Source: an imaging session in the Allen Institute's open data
# A quiet neuron earns 31 rewards while another follows the licking

One neuron in the motor cortex of this mouse was given control of a water spout. The spout arrived on 31 trials in a row, then failed on six in a row. That looks like a skill gained and then lost, but the neuron gave no sign of skill. It produced no clear burst of activity during the whole task. Its resting glow was enough to move the spout, and the rewards stopped as the glow faded.

The session therefore shows something it was not designed to show: the upper layers of motor cortex in a mouse whose water simply comes toward it. Activity was very unequal. Of 31 cells, one was strongly engaged in every bout of licking, about a dozen carried a faint copy of that signal, and together they gave little warning of the first lick. Much of the remaining pattern came from the brain itself moving as the mouse licked.

## The circuit and the task

Layer 2/3 of primary motor cortex combines sensory and other long-range input with local recurrent connections, and passes the result to the deeper layers that command movement. A brain-computer interface tests how flexible this circuit is by making reward depend on one chosen cell. In a published version of the task, covering 78 sessions in 10 mice, the chosen cell raised its activity within minutes, and by more than the cells around it ("Functional reorganization of motor cortex connectivity during learning", bioRxiv, 2026). Those experimenters avoided silent cells, because a silent cell gives the animal no feedback to learn from.

Here, 31 hand-picked cells about 150 µm deep were imaged 58 times a second, for 104 seconds with no stimulus and then for eight minutes of the task. Brightness stands in for firing, and changes are given as a percentage of each cell's baseline. Each measurement also includes light from the surrounding mesh of axons and dendrites, the neuropil. The records name neither the cell type nor the fluorescent indicator. The mouse was a three-month-old male of a Cas9 line, five days into water restriction and so probably early in training.

Each trial began with a tone and the spout 7 mm from its final position. The spout advanced whenever the chosen cell, called the target cell here, was brighter than a fixed threshold, and it went faster the brighter the cell was. If it arrived within ten seconds, a lick released water. The spout then stayed within reach for at least three seconds and until the cell's signal was briefly low, which once took half a minute. The signal sent to the spout matched the target cell frame by frame and matched no other cell, which confirms both the cell's identity and the timing. All numbers below come from this one session.

## The target cell moved the spout by glowing

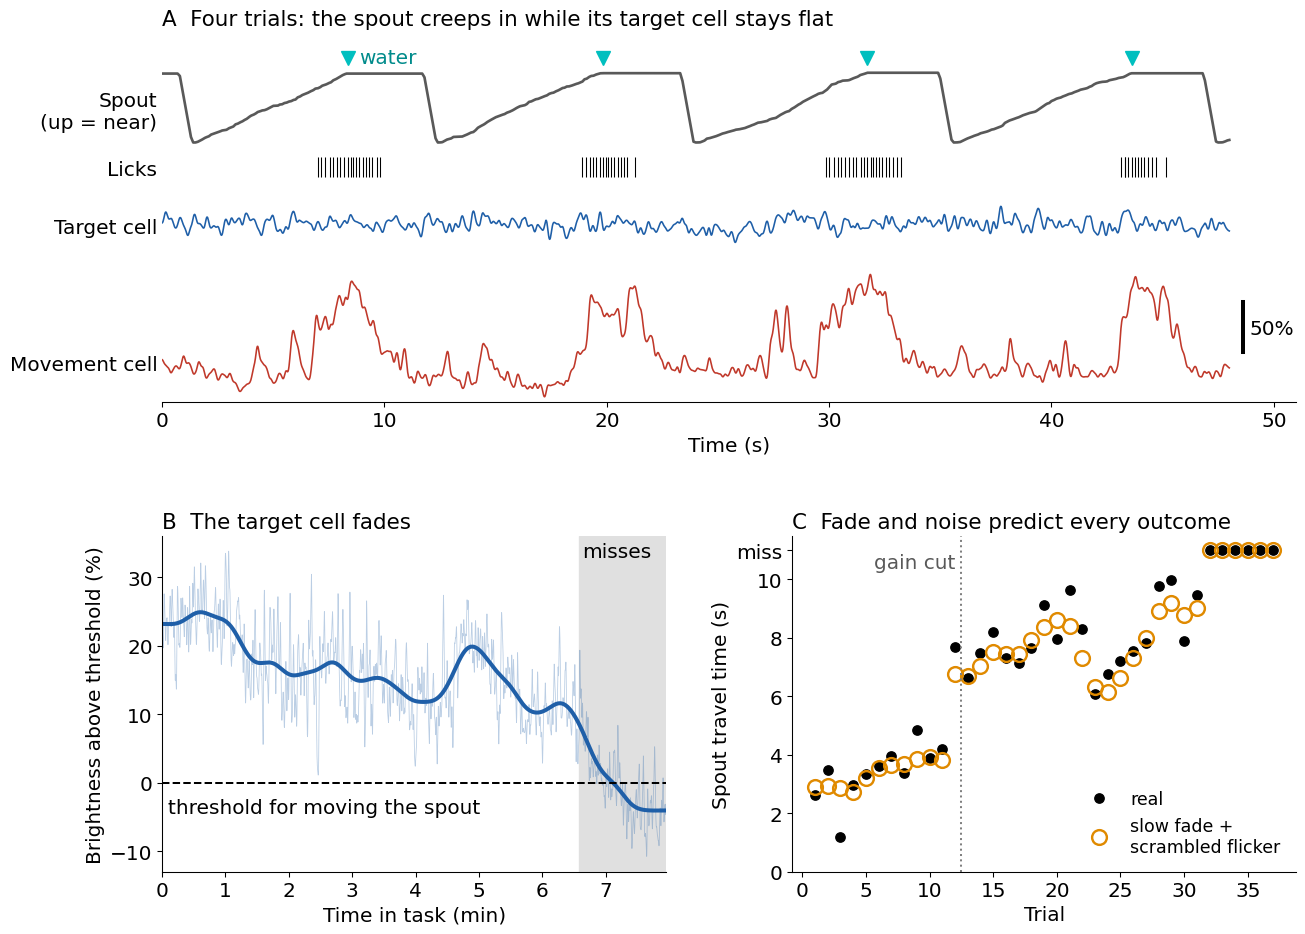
The target cell never brightened by as much as 30% for a few tenths of a second, a level that the most active cell passed about 100 times. About 95% of its variance was frame-to-frame noise. It was no brighter while the spout approached than between trials (a difference of −0.3%, where chance gives about ±0.5%), and it developed no trial-related rise as the session went on. It may have fired spikes too small to see, but it showed no sign of working the spout.

It did not need to. The published task sets the threshold at the cell's resting level, but this cell was already 13% above its threshold at rest. In the first minute of the task it sat 24% above, and 87% of frames were bright enough to push the spout forward. The spout therefore crept in at a nearly steady speed (panel A). From the thirteenth trial the gain, the speed produced by a given brightness, was cut by 46%. Travel time went from a median of 3.5 seconds to 7.8, and the cell did not compensate. The twelfth trial was slow only because the imaging stalled.

Meanwhile the cell faded, losing 22% of its brightness between the first minute and the last, against 6% for the median cell. As it sank toward the threshold, the misses began (panel B). Its slow trend, with all faster fluctuations scrambled in time, reproduces the outcome of all 37 completed trials and predicts travel times with a typical error of 0.4 seconds (panel C). The match holds among the low-gain trials alone (correlation 0.85). Without the fade, the same rule would have paid on all 37. Without the gain cut, it would have paid on 34.

The cause of the fade is unknown. The baseline of the most active cell fell by a similar 20%, which would fit a local change in the light path or in focus. But more than half of the fade came after the last reward, so a fall in steady firing once the water stopped could have deepened it. Either way, the timing of the target cell's activity had almost no bearing on reward, so the circuit had little to learn from. The session says nothing against this mouse's ability to learn the task.

## One cell is strongly engaged in every lick bout

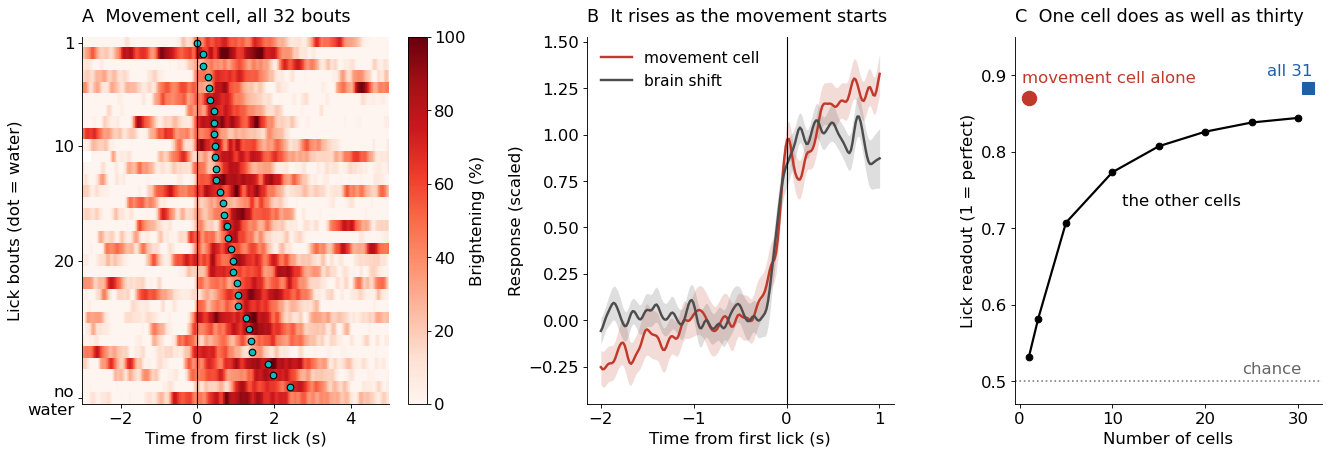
The mouse licked in bouts of about two seconds, at six to seven licks a second. One cell, called the movement cell here, lit up in all 32 bouts that met the approaching spout (panel A). Over the first 1.5 seconds it stood 34 to 80% above baseline, typically 56%, and this response neither grew nor shrank over the session. Its rise was about four times that of the next most responsive cell.

The cell followed the action more than the water. On the 14 trials in which the mouse licked for more than 0.8 seconds before water came, it was already 53% above baseline during the dry licks, and it reached 63% just afterward. One trial separates the two cleanly. On the first miss the spout came almost all the way, and the mouse licked 17 times for nothing. The cell brightened by 73%, among its largest responses.

The cell also produced 27 distinct bursts with no lick detected nearby. These were shorter, typically 0.8 seconds, but nearly as tall, with a median peak of 63% against 81% in licking. All but four, however, came while the spout was out of reach, when a lick could not be detected. With the spout in reach, 15 of 19 brief bursts of the same size coincided with a stray lick, about twice as many as chance would give. Many of the others may therefore mark licks at empty air. The link was not perfect, since only about half of stray licks drew a clear response. The cell may report the tongue and jaw, or other movements and the arousal that go with licking, which were not measured.

Motion of the image is a poor explanation for this cell. The sideways shift that accompanies a lick bout should have dimmed it, and its brief bursts came with no such shift. Nor did any other cell dim in those bursts, as some should if the focus had moved.

Activity that comes with every bout and lasts through it would suit an inhibitory interneuron that pools input from many neighbours. In a nearby premotor area, fast-spiking interneurons fire earlier and for longer around licking than pyramidal cells do (Journal of Neuroscience, 2023, 43:4234). That identity is only a guess for this cell.

## The circuit reports licking but barely foretells it

The mouse anticipated the water. On 29 of the 31 rewarded trials it began licking before the spout had finished its travel, by a median of 0.3 seconds when the spout was fast and 0.9 seconds when it was slow. The first detected lick came anywhere from 1.2 to 9.5 seconds after the tone, but always within the last 1.8 mm of travel.

The lick sensor cannot detect licks at a spout that is out of reach, so this could have been trivial. But licking bouts also shifted the brain, as inferred from which cells brightened and which dimmed, and that shift began only just before first contact. It never appeared in the last five trials, when the spout stalled 2.4 to 3.9 mm short. Stray licks left the brain still and could have gone unseen, but the mouse seems to have held back its full bout until it sensed the spout nearby, perhaps with its whiskers.

The cells were similarly late. The movement cell was halfway through its sharp rise 0.08 seconds before the tongue touched the spout, and the brain shift was halfway at 0.10 seconds (panel B above). Fluorescence trails spikes, so the cell may lead the movement slightly, but it could as well be receiving a copy of the command or feedback from it. Its average drifted upward over the preceding two seconds, though not reliably from trial to trial.

All 31 cells together could tell the last quarter second before contact, when the movement was already starting, from an earlier moment in the same approach on 22 of 26 held-out trials. For two windows further back, covering 0.25 to 1.25 seconds before contact, they managed 11 and 13 of 26, which is chance. One cell showed a marginal rise of 4% in the second before licking, and only one brightened reliably around the start of a trial, by about 6%. Preparatory activity is well known in motor cortex, and a small, noisy sample could miss it. But a lick triggered by an arriving object may also need little preparation here.

Once licking was under way, one cell was enough to report it (panel C above). On a scale where 0.5 is chance and 1 is perfect separation of quarter-seconds with and without a lick, the movement cell scored 0.87 on held-out data. All 31 cells scored 0.88. Without the movement cell, a typical single cell scored 0.53, ten scored 0.77 and all thirty scored 0.84. The displacement of the brain scored 0.86 when inferred from these same cells, and 0.83 when taken from the microscope's own motion tracker, so a good readout alone does not prove that a signal is neural.

## Licking moves the brain and creates a false sequence

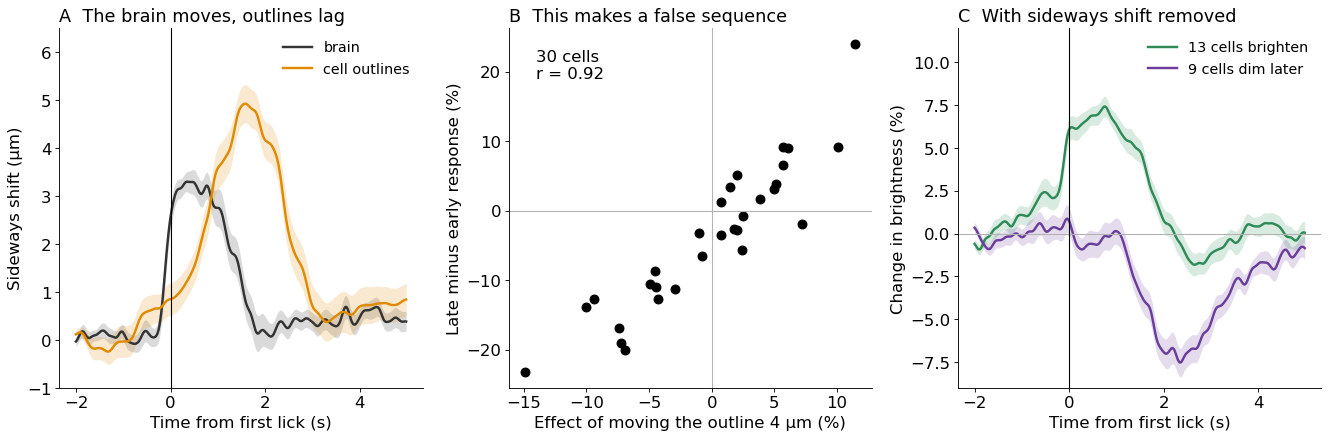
At first sight the other cells formed a tidy sequence. Some brightened at the first lick and dimmed two seconds later, while others did the reverse, as though one group began the bout and another ended it.

Most of this is mechanical. At the start of a bout the tissue slid sideways, by about 3 µm judging from the cells and 5 µm by the microscope's coarse tracker, presumably pushed by the muscles of the jaw and neck. The microscope moved its measuring outlines to follow, but only about once a second. The outlines first trailed the cells, then stayed displaced after the cells had returned (panel A).

Each jump of the outlines revealed how much a given cell's signal depends on position. A 4 µm step changed brightness by as much as 15%, upward in some cells and downward in others. This purely geometric property predicted each cell's swing from early to late in the bout, with a correlation of 0.92 across the 30 cells (panel B). The prediction was as good, 0.90, from jumps that happened away from any licking. A few micrometres of movement thus produced a repeatable pattern, different in every cell and locked to behaviour, that needed no firing at all.

## A faint shared rise is followed by a slow dimming

Two effects survived removal of the sideways shift (panel C above). Both repeated across alternate trials, with a correlation of about 0.9 between the patterns in the two halves.

First, 13 of the 30 cells brightened during licking by more than chance allows, by 3 to 13% and typically 6%. One dimmed. The target cell was a borderline case, at 2 to 4%, and its rise came when the spout had nearly arrived. Few of these cells produced large transients of their own: in the whole sample only three cells had ten or more. The faint rise may therefore reflect movement-related input in the surrounding neuropil as much as spikes in the cell bodies. Movement in depth could also contribute.

Second, at least nine cells dimmed by about 6%, reaching their lowest point 2.4 seconds after the first lick. The dip kept to its own schedule. It came no later when the bout was longer or the water was delayed, and it followed the unrewarded bout too. It was nearly as deep at moments when the outlines sat properly on the cells. It was weak or absent, about 1%, after the movement cell's brief bursts with no detected lick.

Inhibition that ends a movement should follow the end of that movement. A fixed delay from the start better fits blood vessels, which widen a second or two after activity begins and absorb more light. Vessels are known to produce apparent responses in neurons that carry only an activity-independent fluorescent protein ("Quantification of the effect of hemodynamic occlusion in two-photon imaging of mouse cortex", eLife, 2025). No vessels were measured here, so this is only the likelier reading, and a delayed fall in firing or a slow change in focus remains possible.

## The same pattern appears without the task

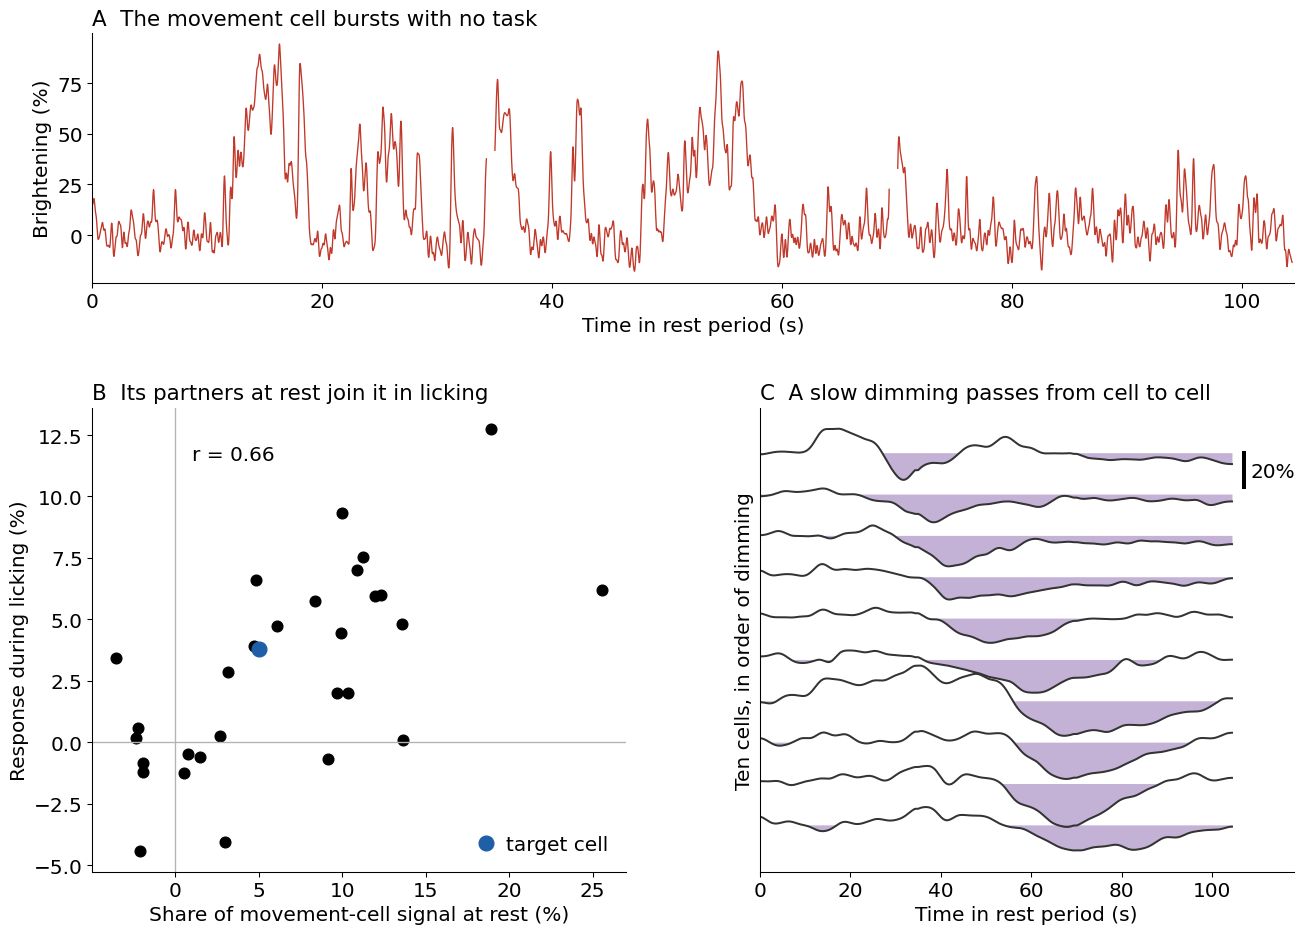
The movement cell did not need a tone or a reward. Before the task it spent 18% of the time more than 30% above baseline, compared with 25% during the task, and its largest peak, 94%, was as high as those in licking (panel A). Its two longest episodes coincided with small shifts of the brain, so the mouse was probably moving then. In the last 45 seconds the brain held still and the cell gave only smaller events.

The other cells followed it to different degrees, and largely kept their degree of coupling across conditions. Cells that rose with the movement cell at rest tended to be those that rose during licking (correlation 0.66 across 30 cells; panel B). With the timing scrambled, this correlation stayed within ±0.52 in 95% of tries. It depended on the episodes in which the brain moved, and fell to about 0.45, within chance, without them. The match was closer and firmer, 0.89, between rest and the stretches of the task with no detected licks.

The pattern therefore does not need the task, though it may need the same movements, since licking was not monitored at rest. The simplest mechanism is a common input related to movement or arousal, which drives one cell hard and reaches the others, or the fibres around them, with fixed and unequal strengths. Nothing here shows that the movement cell drives the rest, and no two of the 31 traces appear to be the same cell.

## An unexplained dimming passes from cell to cell

The rest period held one more surprise (panel C above). Ten cells dimmed by 13 to 25%, each for roughly 7 to 30 seconds, and then largely recovered. They did so in turn, the first reaching its low point at 32 seconds and the last at 71. Cells that the experimenter had outlined consecutively, and that were probably neighbours, dimmed at similar times. The deepest dips came while the brain showed no sideways movement.

The order suggests something travelling slowly across the field, although the cells' positions were not available to confirm it. A spreading depolarization, the slow wave that silences cortex after injury, would begin with a very large surge of calcium, and there was none. The movement cell also kept bursting through the first part of the event. A drifting shadow, from something in the fluid above the brain or from a local change in blood supply, is a more plausible guess.

Whatever its source, the event shows that a cell's baseline in this preparation could change by a fifth within a minute, while other cells held steady. At the lower gain, a change of that size in the target cell was the difference between a reward on every trial and none.

